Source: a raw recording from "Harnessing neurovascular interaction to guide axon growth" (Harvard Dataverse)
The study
The authors grow microvessels from human brain endothelial cells (hCMEC/D3, unlabelled) and GFP-labelled human brain vascular pericytes in collagen/hyaluronan gels inside microfluidic devices, with or without interstitial flow, as part of work on blood vessels and axons. No neurons or axons are described in this assay.

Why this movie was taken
It is one of many fields recorded for the barrier assay. 4-kDa FITC-dextran is perfused through the gel, outside the vessels, at about day 5; other recordings add thrombin. This gel is read from the file name as grown without flow; no thrombin is named. Pump rate and perfusion onset are unrecorded. Live, single confocal plane; grey is 488 nm fluorescence, combining GFP (bright cells) and dextran (diffuse); cells or lumens that exclude dye look dark. Fields were not chosen for content, and one need not contain a lumen. 72 frames, 0.82 µm/pixel: frames 1-60 cover 0-59 min at 1 min steps; after a pause, frames 61-72 cover 65.4-76.4 min. Fixed contrast, gamma 0.7, smoothed and shrunk. Not registered: gel or focus drift can shift cells or take them out of the plane.

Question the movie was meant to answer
How does dextran fluorescence inside and outside microvessels change over time during perfusion without thrombin?

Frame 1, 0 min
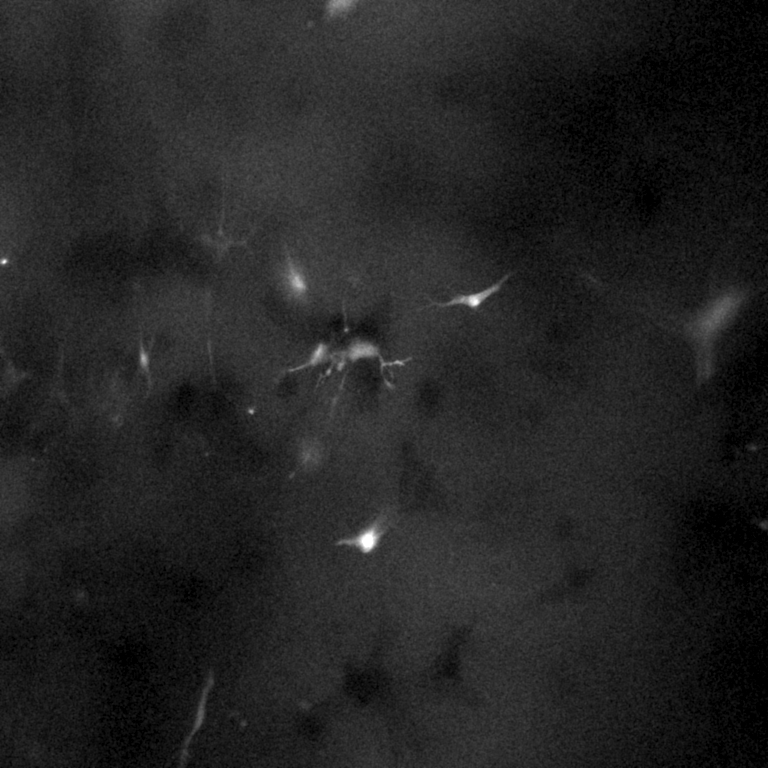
This gel holds two human brain cell types: hCMEC/D3 endothelial cells, which can assemble into microvessels, and GFP-expressing vascular pericytes, which in brain capillaries wrap the endothelium and support its barrier. In vivo, tight junctions between brain endothelial cells strongly restrict passage between cells, although hCMEC/D3 layers are known to be leakier to small tracers. The collagen/hyaluronan matrix should let 4-kDa dextran through readily, so the assay asks whether dye supplied outside the vessels stays out of their lumens or crosses the wall.

At this point the matrix already carries a weak, uneven diffuse signal, probably early dextran plus background and out-of-focus GFP, so perfusion may have only begun to load this region. The pericytes are spread and embedded: some are spindle-shaped with tapering processes, and a central cell or pair extends short, branched processes beside a dark area. That position would suit pericytes lying on an endothelial structure, but contact is not resolved. The small dark patches, including the angular ones in the lower gel, are probably unlabelled endothelial cells or cords excluding dye. None shows a clear wall around an open lumen, and the broader dark zones may simply be poorly loaded or unevenly lit gel.

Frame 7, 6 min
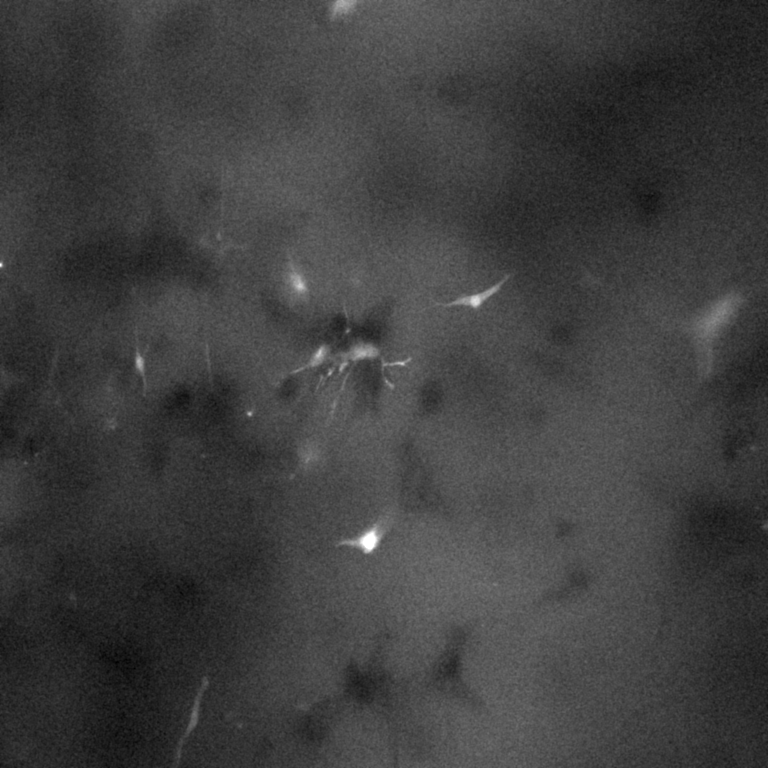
The 4-kDa dextran is loading the matrix: diffuse fluorescence climbs steadily across most of the gel, most strongly in the lower right, with no sharp front. The pericyte bodies do not brighten in step, so this is dye arriving, which supports the earlier idea that perfusion had only begun here. A molecule this small should diffuse a few hundred micrometres through such a gel in six minutes, so diffusion could account for much of the spread, with pressure-driven flow possibly adding to it.

The angular and small rounded patches now stand out more clearly because dye fills the matrix around them, strengthening the case that they are unlabelled cells or cords excluding dextran. Their slight brightening cannot be read as leakage, since dye above and below adds haze, and no lumen is resolved.

The left-hand pericytes shift together by several micrometres while the central group barely moves, which suggests local gel deformation rather than migration.

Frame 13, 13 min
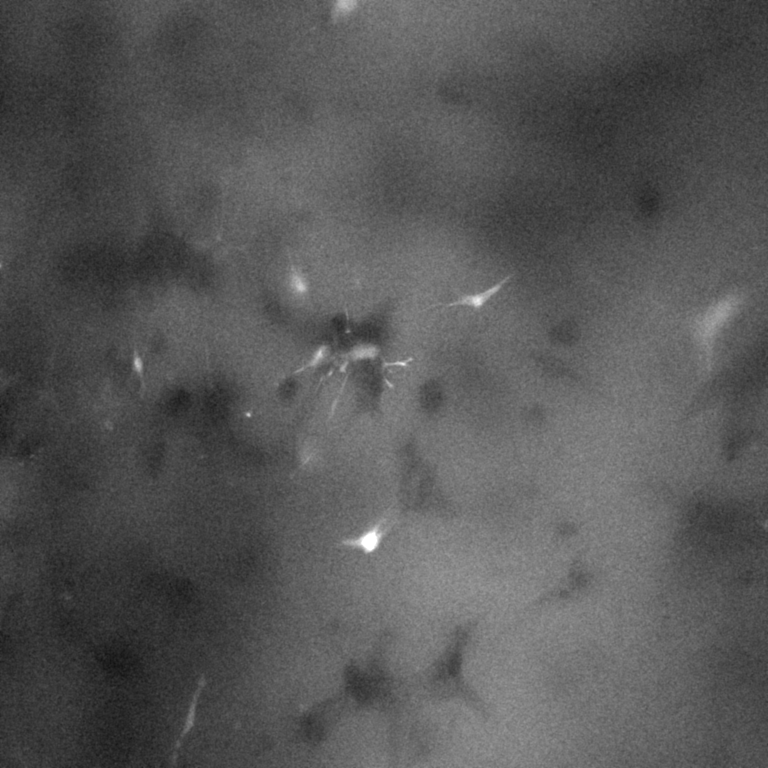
The matrix is now taking up 4-kDa dextran at close to its fastest: the diffuse signal between the cells rises in the lower-right gel about a fifth faster than over the first six minutes, while the left gains about a third as much at an unchanged pace. The left gel brightens throughout rather than waiting its turn, so its dimness need not mean dye arrives there later; uneven optics, shadowing or less accessible gel could account for it as well as a more distant source. The far lower-right margin, dark earlier, also brightens, so part of that dark zone was probably poorly loaded gel; a blurred darker patch persists within it.

The small rounded and angular bodies remain darker than the filling matrix. Several have tapering extensions, as spread cells do, which fits unlabelled endothelial cells whose intact membranes keep dextran out of the cytoplasm. That is exclusion by individual cells, not evidence of a sealed vessel wall, and the dark space beside the central pericytes still shows no definable lumen.

The central pericytes hold their position. Fine processes fade there and on the left, where cells also shift together by 2–3 µm, so gel or focus drift is likelier than retraction.

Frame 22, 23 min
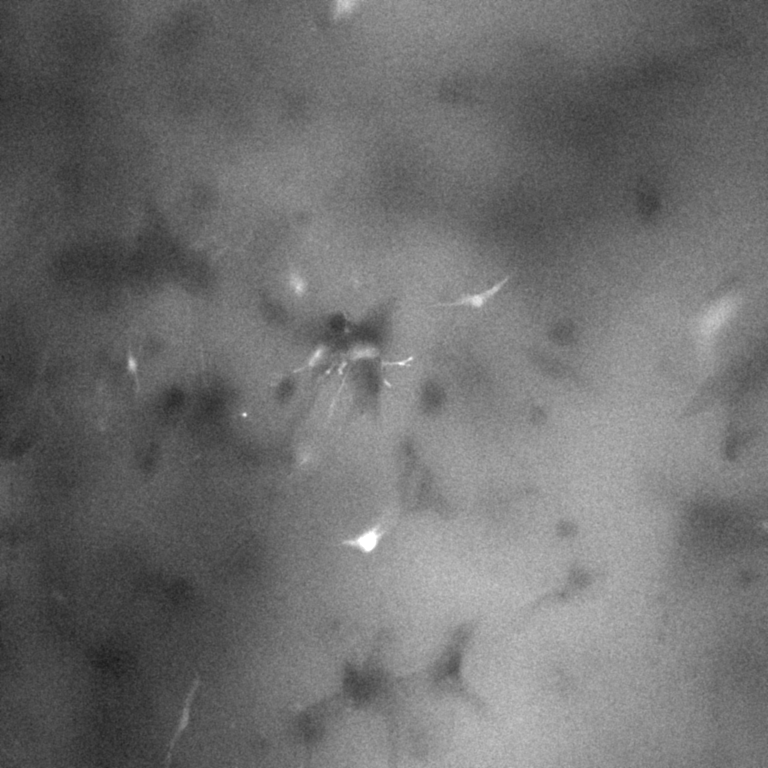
The matrix is still gaining 4-kDa dextran: the diffuse signal rises progressively through the lower-right gel and more weakly on the left, possibly with smaller gains towards the end, as expected when gel approaches its source concentration.

The blurred patch near the right margin brightens slightly but stays clearly darker than its surroundings. Dextran this small should cross tens of micrometres of open gel within a minute or so, so slow loading now explains the patch poorly. A dye-excluding cell cluster or cord slightly out of focus, or optical shadowing, is likelier. The tapered and angular bodies also keep their shapes and contrast, consistent with intact unlabelled cells. The dark space beside the central pericytes persists too, but without a visible wall it cannot be called a barrier-protected lumen.

Left-hand pericytes and neighbouring dark cells move outward together by a few micrometres while the central group stays put, strengthening the case for gel deformation over migration.

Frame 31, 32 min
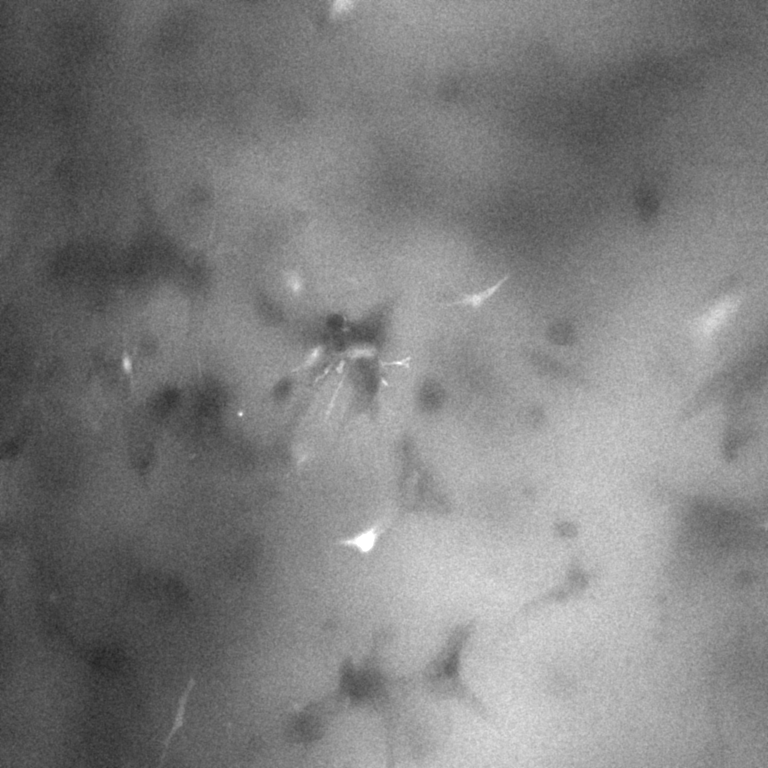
The gel is still loading with 4-kDa dextran: diffuse signal between the cells rises over these nine minutes, again most in the lower-right matrix, but at roughly two-thirds of the previous pace, so uptake is slowing without having reached a plateau. Dye this small should take roughly half an hour to diffuse across a field this wide, so a rise this long probably reflects loading from a more distant source, or a supply concentration that is itself still climbing.

The tapered and angular bodies and the patch at the right margin keep their outlines and stay darker than the matrix, as intact unlabelled cells should. The dark triangular body beside the lower bright pericyte now resolves as darker borders around a narrow, paler core that is still dimmer than open gel. This could be gel caught between two cells, a thin part of one cell, or a small dye-containing space, so it is not yet a lumen.

Left-hand cells shift outward by about 4 µm, the central pericytes by about 2 µm, and cells near the right margin hardly at all. This graded displacement, now including the central group, fits a stretching gel better than independent migration; the left-hand pericyte's fading processes probably slipped out of focus.

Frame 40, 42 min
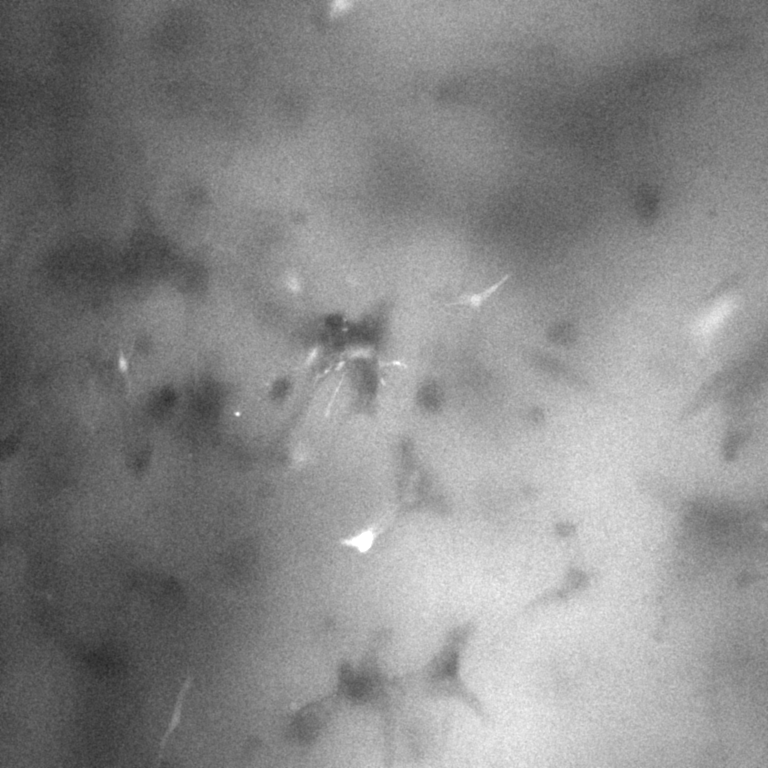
The matrix is still taking up 4-kDa dextran, but more slowly: the diffuse signal rises by about an eighth in the lower-right gel and by about a tenth on the left, so the dim and bright regions are slowing together. Loading is therefore incomplete or the supply is still rising, and no plateau is established.

The tapered and angular bodies keep their shape and remain darker than the matrix, as intact unlabelled cells should. The dark area beside the central pericytes has rounded lobes, so it is more likely a cluster of dye-excluding cells than an open lumen. Without a resolved lumen, its darkness says nothing about barrier function.

Pericyte processes bordering that cluster change appearance: the forked tip becomes fainter and simpler and the bright segment looks more arched. In the adult mouse brain, pericytes extend processes along capillaries over days (PMC6057109); cells in a young gel might move faster, but a focal change is likelier here, because left-hand cells again move outward together by about 3 µm, central cells move less and right-hand cells barely move. That pattern still fits slow stretching of the gel.

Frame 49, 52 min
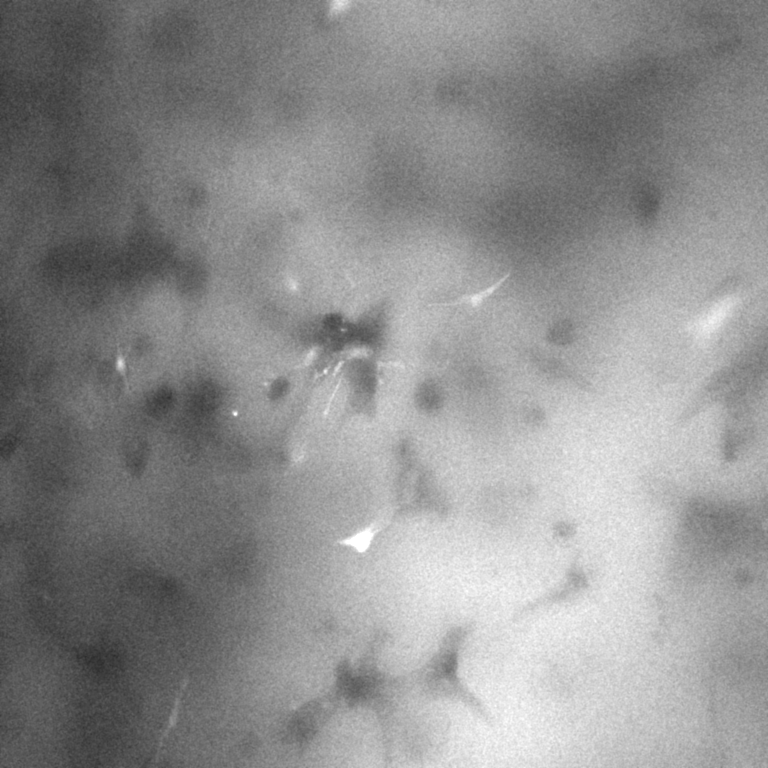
Dextran loading continues to slow but has not levelled off: over nine minutes the diffuse signal rises by about 8% in the lower-right matrix and about 6% on the left. The lower-right gel now gains at roughly a quarter of its fastest rate, as expected for gel approaching its dye supply. Because the left slows in the same way, its persistent dimness probably owes more to optics, shadowing or less dye-accessible gel than to late arrival.

The dark tapered and angular cells keep their shapes and keep excluding dye. The central cluster's forked right-hand process fades steadily and is now faint, while the pericyte to the upper right of the cluster keeps a weak left-hand process and loses a little body signal. Other cells hold their GFP signal, so a slow change in depth is likelier than bleaching of the whole field, although retraction of the forked process cannot be excluded.

Left-hand cells move outward by only about 2 µm while right-hand cells stay nearly still, so the gel stretch is slowing too. The pale core of the triangular body is unchanged, and no lumen is established, so wall permeability remains untested here.

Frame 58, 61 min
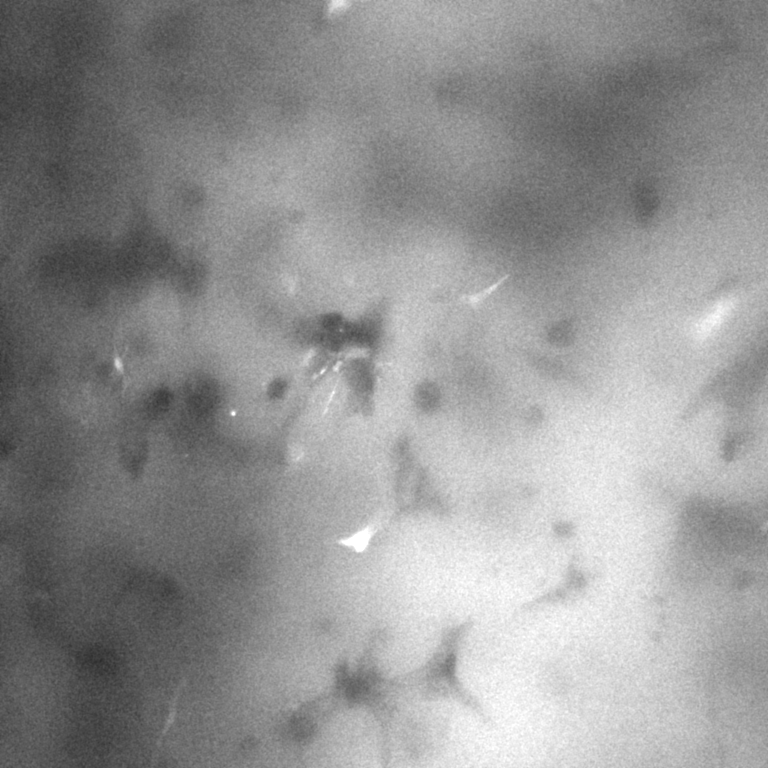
Dextran loading continues to flatten. The diffuse signal rises by about 5% in the lower-right matrix and about 4% on the left over these nine minutes, as expected for gel nearing balance with its supply, although a slow rise is still under way.

The pericyte to the upper right of the central cluster goes on dimming gradually, its left-hand process included, and the cluster's forked process is now almost lost against the dye. The right-margin pericyte meanwhile gains a little signal over the dye, so a gradual change in depth still explains these opposite trends better than coordinated retraction or uniform bleaching. The tapered dark cell keeps its thin extension.

The branched cells in the lower gel still exclude dye and appear linked by a faint strand, possibly touching processes of an endothelial network, but no lumen is visible. The bright central-lower pericyte keeps its process directed at the neighbouring triangular dark cell; contact is possible but unresolved. Left-hand and central cells drift outward by only 1–2 µm, so the gel stretch is dying down.

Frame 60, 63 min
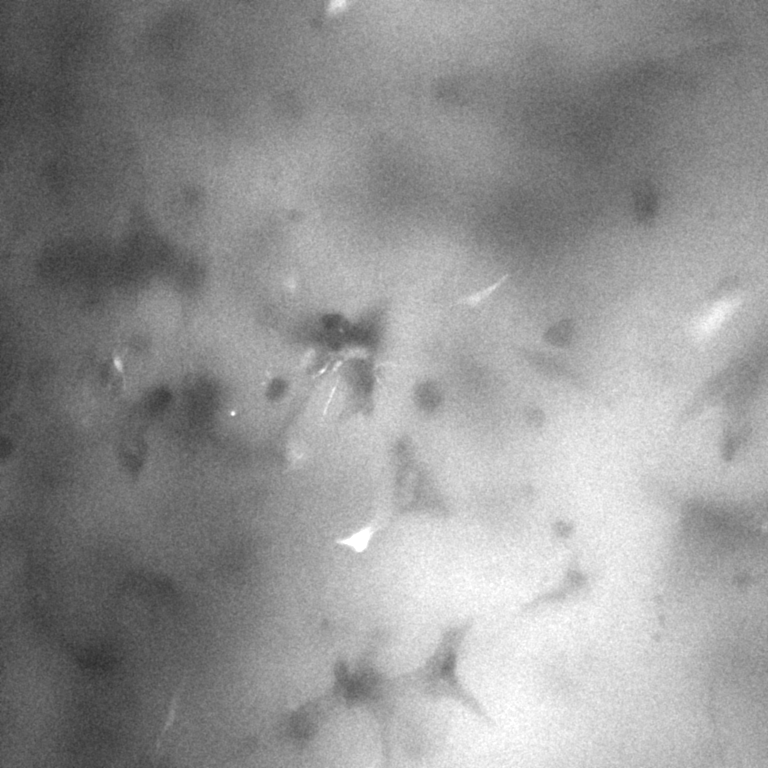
The gel and its cells are essentially unchanged over this short interval. Dextran between the cells rises by less than 1%, which fits a matrix still creeping towards balance with its supply; two minutes is too short to separate that creep from a true plateau.

The pericyte processes and the arms of the dark cells show no change beyond frame-to-frame noise, so there is no growth or retraction to explain here. The faint left-hand process of the upper-right pericyte is close to the limit of what can be seen above the dye.

The triangular dark cell near the bright pericyte keeps the paler core seen earlier, narrower than ten micrometres and still dimmer than open gel. It could be gel between two cell bodies, a thinner part of one cell, or haze from dye above and below, so it is not evidence of dye entry or a lumen. Cells barely move, so gel stretching has almost stopped, and wall permeability remains untested.

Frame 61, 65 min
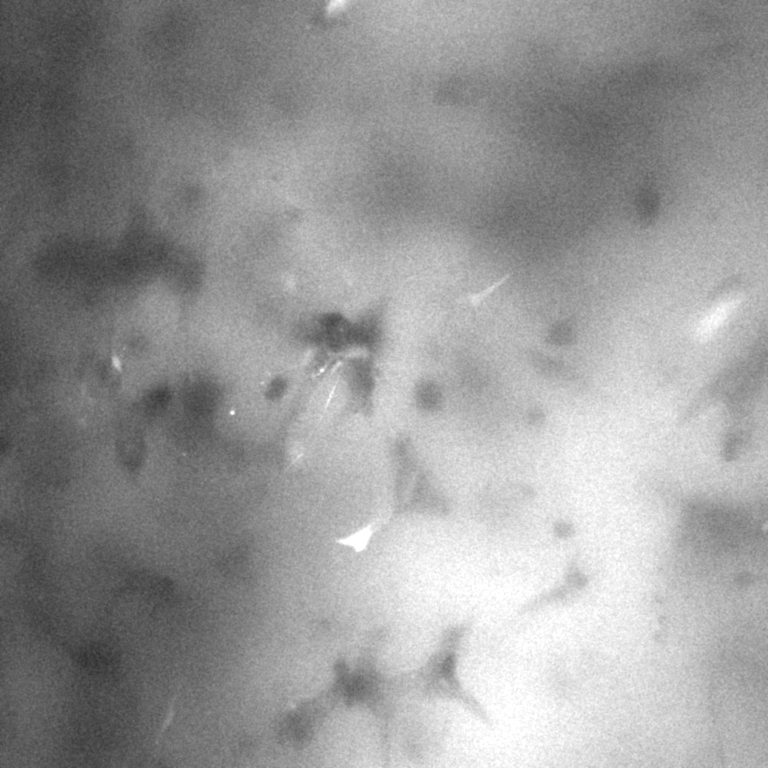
The matrix holds more 4-kDa dextran signal than before: the diffuse fluorescence steps up by about 6% in the already bright lower-right gel and by 2–5% elsewhere. No frames exist between 59 and 65.4 min, so the earlier "61 min" and "63 min" labels must be too late, and this step spans the pause of about six minutes. The slowing curve before the pause would have added only about 2% in the lower right, so continued slow loading explains part of it at most. The gain is largest where dye had lately been accumulating fastest, which fits extra dye reaching the gel, perhaps through a change in supply, better than a uniform change in illumination. Another field of this recording set with the same pause steps up in the same way, so a cause shared by the fields is likelier than a local depth shift.

The tapered, branched and rounded dark cells keep their shapes and stay darker than the brighter matrix, as expected for intact cells excluding dextran. The triangular dark cell's paler core is unchanged in form and brightens in step with the gel around it. Left-hand cells lie 1–2 µm further out and those at the right margin slightly the other way, so the field was stretched a little more during the pause. Wall permeability remains untested.

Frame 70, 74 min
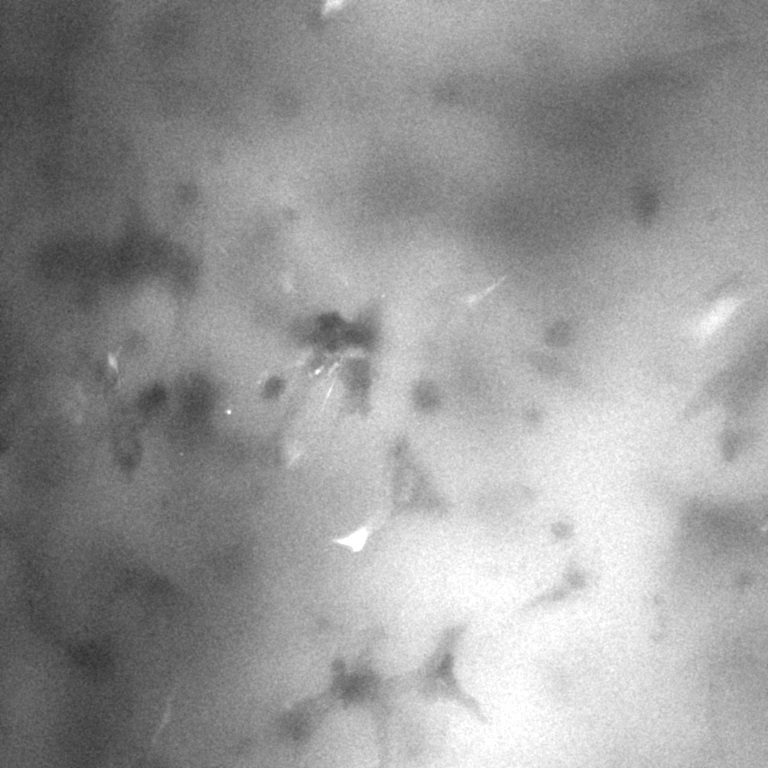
The matrix has stopped gaining visible 4-kDa dextran: over nine minutes, the diffuse signal in the lower-right gel and on the left stays within about 1%. The slow loading seen before the pause would have added a further 2% or so in the lower right, so the supply has probably stopped rising or the gel has reached balance with it. That also means slow loading alone cannot explain the step across the pause; extra dye delivered around that time, followed by a steady or halted supply, is likelier but unproven.

The gel itself starts to move again. Left-hand cells drift outward by about 3 µm and central cells by about 2 µm, with those near the right margin shifting by less than 1 µm, although drift had almost stopped before the pause. Renewed stretching together with the dye step suggests a change in pressure, flow or handling when recording resumed, which the movie does not report.

The upper-right and central pericytes continue their slow fading, and the triangular cell keeps its paler core inside dark borders, as does an oval body on the left. The dark cells still exclude dye, but without a lumen that can be told from gel between cells, wall permeability remains untested.

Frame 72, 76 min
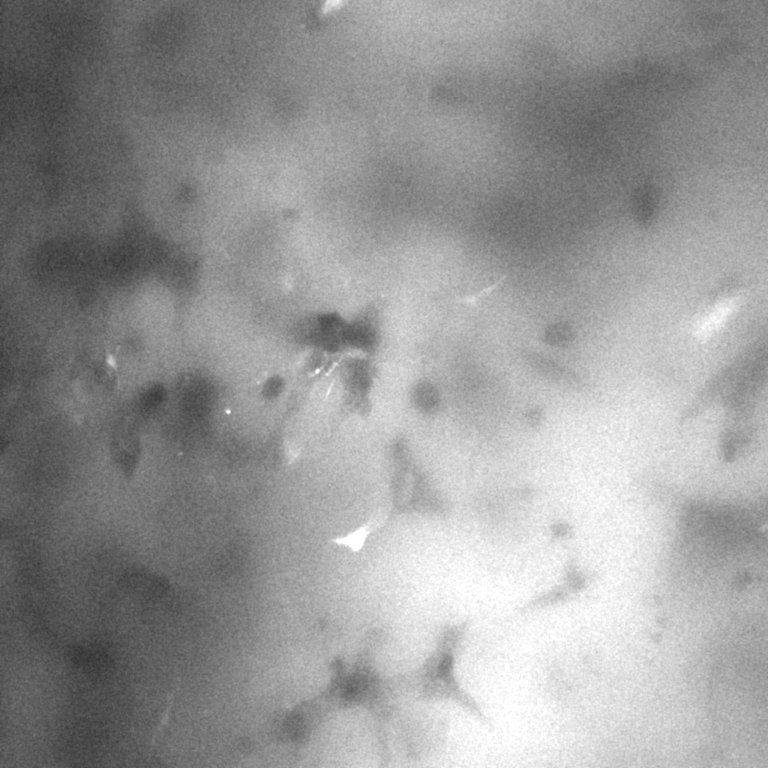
The matrix holds its 4-kDa dextran signal over these two minutes: fluorescence between the cells ends about where it began. This extends the plateau since recording resumed and fits gel close to balance with its dye supply, although steady brightness cannot prove equilibrium.

The cells do not change visibly. Pericyte processes and the arms of the branched dark cells stay within frame-to-frame noise, and the left-hand process of the upper-right pericyte and the forked process of the central group remain barely visible. Cells on the left move by only about 0.2 µm, so the renewed stretching has nearly stopped.

The triangular cell keeps its pale core at the same brightness relative to the gel, about 85% of it against nearly 80% for the dark borders, so its interior is not gradually filling; a gap between cells or a thin region remains possible, and a small dye-containing space cannot be excluded.

The dark cells still exclude dextran, probably because their membranes are intact. The movie therefore shows dye loading outside cells and then levelling off, but without an established lumen it cannot show whether dye crosses a microvessel wall.

